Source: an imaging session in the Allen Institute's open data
# While an impatient mouse waits, inhibitory cells in visual cortex slowly grow more active

This mouse could not stop licking. Its task was to wait for a repeating picture to change, and every early lick postponed the change. A picture that lasted 10 to 14 flashes when the mouse held back therefore stayed for a median of 34, and once for 114, nearly a minute and a half. The animal ran an unplanned experiment on what cortical inhibitory neurons do when the same thing keeps happening.

They did not fade. Their extra response to a new picture was over after one flash, and the response then held steady for the rest of the wait. Underneath it, their background activity climbed, by about half in one group that is commonest near the surface, until the next picture knocked it down. That reset seemed to come whether or not the mouse reported the change. The cells followed the history of the screen closely and said remarkably little about what the mouse would do.

## The circuit and the experiment

Inhibitory neurons in the upper layers of primary visual cortex fall into a few families, known from other work. Parvalbumin (PV) cells inhibit the cell bodies of excitatory neurons, and somatostatin (SST) cells inhibit their dendrites. VIP cells mainly inhibit SST cells, which inhibit them in return. Layer 1 has its own interneurons, which in auditory cortex deliver prolonged inhibition to dendritic tips (Abs et al., 2018, Neuron). More activity in inhibitory cells can thus mean either more or less inhibition of the excitatory ones.

Here all these families could express the calcium indicator jGCaMP8s, and nothing in the recording tells them apart. The session yielded 572 cell bodies in one adult female mouse, imaged about 9.5 times a second at eight depths from 38 to 294 µm, spanning roughly layers 1 to 3. Activity is given as percent change from baseline fluorescence (ΔF/F), with standard errors. "Inferred firing" is an estimate with the slow decay of calcium removed.

The mouse was at a late stage of training with eight natural images. For an hour, an image appeared for 0.25 s every 0.75 s, with grey between, and a lick just after a change earned water. No flashes were omitted. Five minutes of grey screen came before and after, and a short film ended the session.

The mouse was rewarded on 93 of 115 scored changes (81%). It also licked after 27% of repeated flashes, and it aborted 1,035 of 1,171 trials. It mostly shuffled on its wheel, exceeding 5 cm/s only 7% of the time.

## Most cells follow the image, but many near the surface rise before it

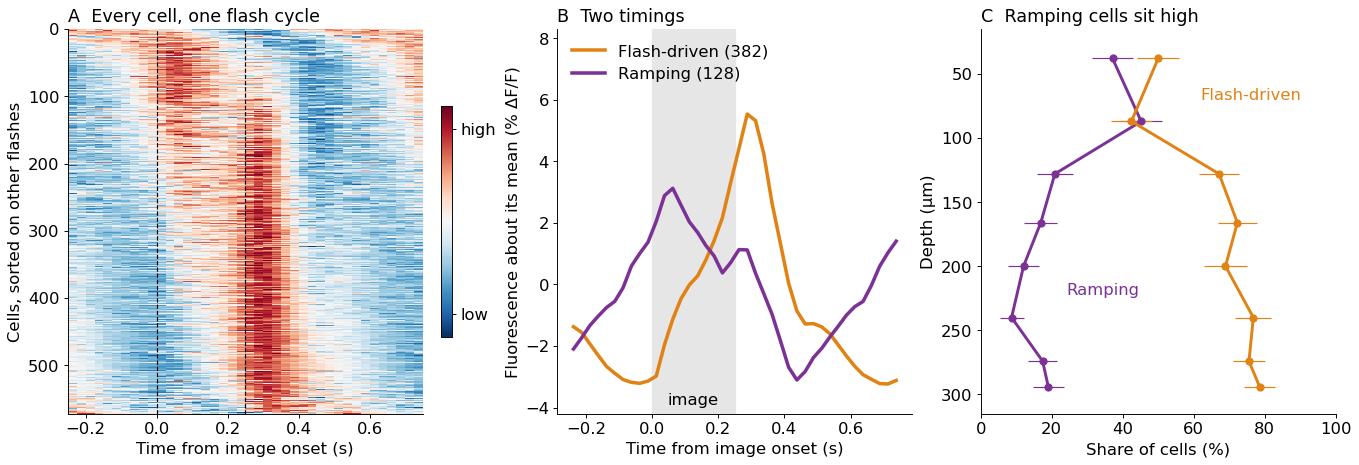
Two thirds of the cells (382) were flash-driven. They began to rise within about 50 ms of image onset and peaked at a median of 0.29 s, just after the image vanished, though these times may be off by a few tens of milliseconds. Another 128 cells (22%) were ramping cells, which rose more during the grey gap than in response to the image. They were lowest about 0.44 s after one onset, climbed through the gap, peaked 0.06 s after the next onset and then fell. The two groups are ends of a continuum, but each cell kept its place on it: ramp size correlated at 0.93 between independent halves of the data.

Ramping cells made up 41% of the cells at 38 and 87 µm, about 13% between 166 and 240 µm, and 18% in the two deepest planes. The ramp kept about two thirds of its size when the mouse was still and not licking. It was not borrowed from the neuropil, the surrounding mesh of fibres, whose fluorescence fell while these cells rose. The neuropil does answer each flash, and subtracting it in full leaves only half the cells flash-driven, with ramping still commonest near the surface.

VIP cells are known to ramp between familiar images in this task and to be suppressed at image onset (Garrett et al., 2020, eLife). Many of the ramping cells are probably VIP cells, and the flash-driven group probably includes most of the PV and SST cells. The abundance of ramping at 38 µm suggests that layer 1 interneurons take part too. Timing is a weak guide to identity, however. The two groups were equally coupled to wheel movement (median correlations 0.23 and 0.22) and followed the film about equally reliably.

## Images hold the ramping cells down, some much more than others

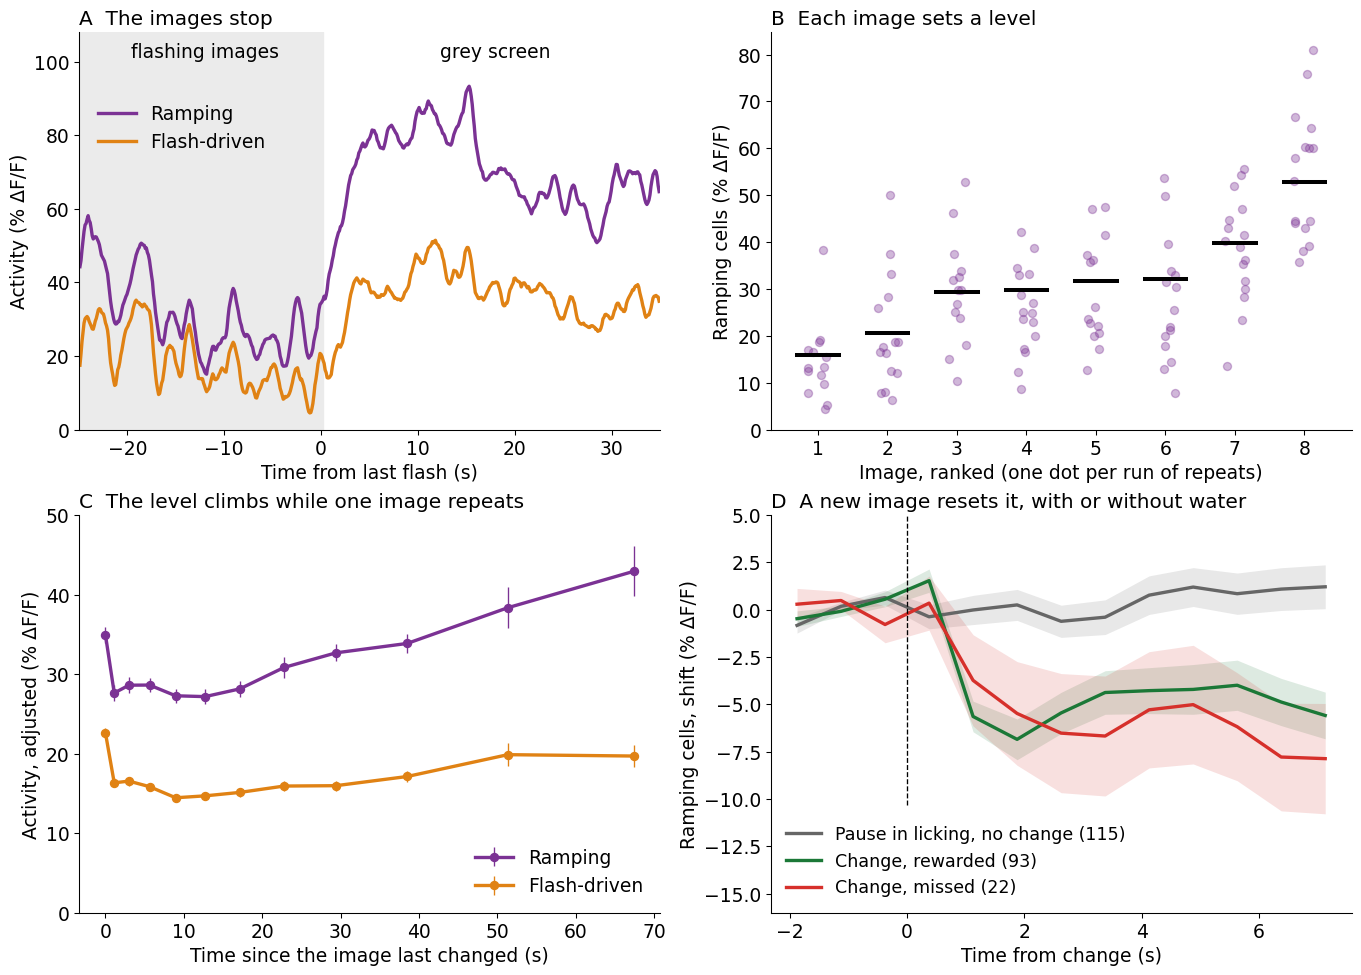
A rise before each image looks like anticipation, but these cells needed no imminent image to be active. Ramping cells averaged 45% ΔF/F on the opening grey screen and 21% in the first four minutes of the task. They averaged 36% in the last four minutes and 59% on the grey screen that followed. When the flashes stopped, they rose for about four seconds and stayed high (panel A), sagging later while the mouse sat still. Average wheel movement barely differed across either boundary. Flash-driven cells showed no lasting drop at the start of the task, although they did share in the rise at its end.

Each image also set its own standing level, meaning activity averaged over flash and gap. Ramping cells sat at 16% under one image and 53% under another, close to their level on grey (panel B). Allowing for movement narrowed this only to 21% against 52%, and the eight levels kept their pattern across the two halves of the hour (correlation 0.96).

The preference was shared widely. Of all cells, 43% were most active under the same image and 44% least active under the same other image, where even preferences would give 12.5%. Flash-driven cells ranked the images much as ramping cells did, at levels from 9% to 24% (correlation 0.95). Cells that gained most from a grey screen tended to differ most between the two extreme images (rank correlation 0.60).

High-contrast gratings are known to drive SST cells and suppress many VIP cells (Millman et al., 2020, eLife). One reading is that each flash recruits inhibition onto the ramping cells, and that the ramp is their recovery from it. The most permissive image may offer little contrast to this patch of cortex, but that is a guess, since the pictures were not available. The source of such inhibition is not evident, however. Images that held ramping cells down also quieted the flash-driven cells, and larger flash responses did not go with lower standing levels (rank correlation 0.19 over eight images). Some images may instead withdraw excitation that both groups share.

## The level climbs for a minute, and a new image resets it

As one image kept repeating, ramping cells rose from 27% ΔF/F at 7.5 to 15 s after the change to 40% beyond 45 s, which 23 runs of repeats reached (panel C). These values allow for image, movement and slow drift. The climb averaged 8.0 ± 1.5 percentage points per 30 s and appeared in 35 of the 44 runs long enough to test. Flash-driven cells climbed too, from about 15% to 20%. Half of the ramping cells and 29% of the flash-driven cells rose beyond chance. In all, 196 cells rose and one fell.

The mouse did not move more as it waited. It licked somewhat less, but accounting for that left the climb intact. The climb appeared in both halves of the session and in inferred firing, and it was about 2.5 times steeper in ramping cell bodies than in the neuropil around them.

A growing expectation of water is the obvious explanation, and the 22 missed changes argue against it, because they brought a new image without water. Allowing for each image's own level and for movement, ramping cells had dropped 6 to 7.5 s after a change by 5.2 ± 1.2 points if the mouse was rewarded and by 7.8 ± 2.8 points if it missed (panel D). Similar pauses in licking with no change produced no drop (a rise of 1.2 ± 1.1). When the two clocks were compared directly, time since the last change accounted for the climb (8.5 ± 1.6 points per 30 s) and time since the last reward added nothing (−0.6 ± 1.1). This separation rests on few misses, few of them followed by long waits, and without those allowances their drop was only 3.1 ± 4.6 points.

A plausible mechanism is that the suppression exerted by an image slowly wears out, and a new image restores it through fresh inputs. In agreement, the cells that climbed most were those most active on grey relative to the task (rank correlation 0.59), and the most permissive image produced no climb. VIP and PV cells are known to grow more active during sustained stimulation, though with time constants of only a few seconds (Heintz et al., 2022, Nature Communications).

Two cautions remain. The visible flash response did not weaken, so whatever wears out is not apparent in the average flash-driven cell. And without a pupil measurement, a slow change in arousal that each new image interrupts cannot be excluded.

## The response to a change lasts one flash, whether or not the mouse answers

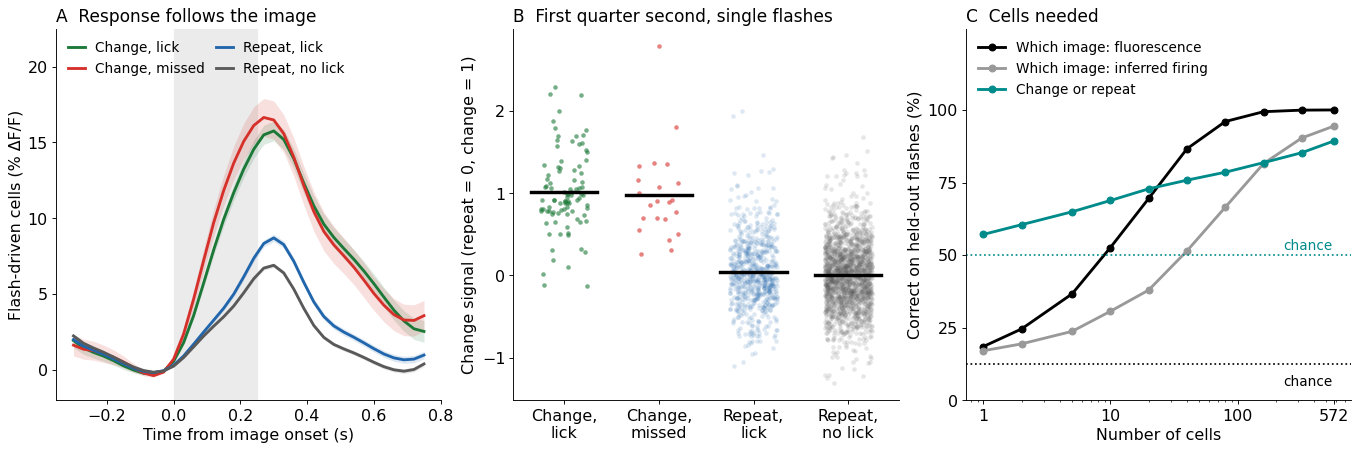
Flash-driven cells rose by 13.8% ΔF/F for a new image and 5.6% for a repeat (panel A). Across the population, 306 cells responded reliably more to a change and only one responded less. After missed changes, where drinking does not interfere, the very next flash was already back to 6.6%. The response was 5.7% around the fifteenth repeat and 6.0% beyond the sixtieth. Such fast, image-specific adaptation probably reflects depression in the excitatory pathways that feed these cells.

Older history mattered little. Changes that ended the longest third of waits gave slightly larger responses than those ending the shortest third, 15.2% against 13.0%, a marginal trend. Neither the identity of the previous image nor the outcome of the previous change had a detectable effect.

Missed changes drove the cells as strongly as detected ones, 14.8 ± 1.2% against 13.6 ± 0.6%. The pattern across all cells in the first quarter second, before most licks, agreed (panel B). On a scale where an ignored repeat is 0 and an average change is 1, detected changes scored 1.02 ± 0.05 and missed changes 0.98 ± 0.12.

Premature licks looked like real answers. They came a median of 0.36 s after a flash, against 0.33 s for rewarded licks. Repeats that drew such a lick gave a response about a quarter larger than ignored ones, with most of the excess arriving around the lick itself (panel A). Yet in the first quarter second, the 687 repeats that drew a lick after the image ended scored only 0.04 ± 0.02. These cells did not mistake a repeat for a change when the mouse did, and they did not overlook the changes it overlooked. The errors probably arise elsewhere, with each flash serving as a trigger for a lick that is already prepared. The excitatory cells, which were not recorded, might tell a different story.

## A few dozen cells match the mouse

Despite their shared preferences, the cells distinguished all eight images (panel C). On held-out repeats, 10 randomly chosen cells identified the image 53% of the time, 40 cells 87% and 80 cells 96%, against a chance level of 12.5%. The code was stable: a readout of all cells learned in the first half hour was essentially perfect in the second. These figures benefit from calcium accumulating over several flashes. With inferred firing from a single flash, 80 cells were right about two times in three and all cells 94% of the time.

Telling a change from a repeat improved more slowly with numbers. Weighting the two cases equally, so that chance is 50%, 20 cells scored 73%, 40 cells 76% and all 572 cells 89%. The whole population reached 86% within the first quarter second. The mouse itself scored 72 to 77%, depending on whether its very earliest licks count as detections, a figure that reflects its impatience as well as its vision.

The contrast probably reflects the form of the two signals. Image identity lies in differences between cells, perhaps because each samples different excitatory neighbours, so every added cell contributes something. A change raises most cells together and must compete with spontaneous swings that also move them together.

## The old image lingers, perhaps only as calcium

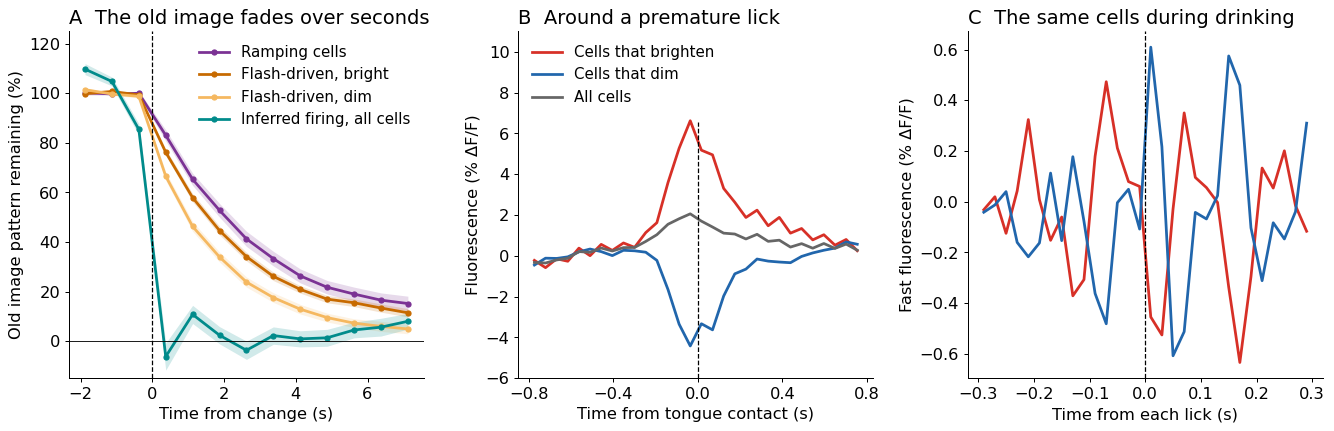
The population appears to remember. During the first flash of a new image, its overall fluorescence pattern still identified the old image on 98% of changes. The old pattern took 1.4 s to fall by half, and 13% of it remained after 6 s. A trace like this is just what a circuit comparing successive images would need.

A plainer cause would suffice. Among flash-driven cells, the half-life was 1.6 s in bright cells and 1.0 s in dim ones, as expected if more indicator holds calcium longer (panel A). Ramping cells held the pattern longest, with a half-life of about 2 s whether bright or dim, so the kind of cell matters too. In inferred firing, about a tenth or less of the old pattern survived into either of the first two new flash cycles. The fresh rise in fluorescence on the first flash already identified the new image 94% of the time.

Inferring firing removes any decay of this speed, whatever its cause, so firing that fades over a second or two is not ruled out. But the session gives no good evidence that these cells keep firing for an image that has been replaced.

## Just before a lick, the brain probably moves

Activity before a flash barely foretold a premature lick. Once the image and recent behaviour were taken into account, the population scored 0.53 to 0.55 on a scale where 0.5 is chance and 1 is perfect, too close to chance to rely on. There was one hint of a slower link. The mouse licked after 23% of repeats of the image that left ramping cells most active, and 33% of the image that suppressed them most. With only eight images, this may be coincidence.

About 0.2 s before the tongue touched the spout, much more seemed to happen. Fluorescence rose in 238 cells and fell in 120, typically by 3 to 5% (panel B), and around contact the score reached 0.81. The same pattern accompanied licks at a grey screen.

Most of this is probably tissue moving through the plane of focus. The rises and falls were near mirror images in time. During drinking, the two sets of cells oscillated in opposition at the licking rhythm, about 7.5 times a second (panel C). That rhythmic pattern alone detected licks almost as well as the best readout, scoring 0.78. In the four upper planes, where the focus drifted 5 to 10 µm over the session, cells that brightened with the drift also brightened with licks (rank correlation 0.66); the deeper planes drifted less and showed little such link (0.10). The population as a whole rose by about 1.6%, so a smaller neural signal may lie underneath.

This movement does not explain the earlier findings. A cell's sensitivity to it was nearly unrelated to its ramp or its slow climb, and discounting it left the early change readout at 86%.

## What the circuit seems to do

In this one mouse, the inhibitory population carried two records of the screen. A fast one, strongest in the flash-driven cells that dominate layers 2 and 3, marked each new image for a single flash. A slow one, strongest in the ramping cells that are commonest near the surface, reflected which image was present and how long it had been there.

If the ramping cells are mainly VIP cells, their climb would gradually release excitatory dendrites from inhibition during monotony, perhaps readying cortex for the next event. If they are mainly layer 1 cells that inhibit dendrites directly, the same climb would turn down a scene that has stopped being informative. Both are guesses, and choosing between them requires the molecular identity of these cells.

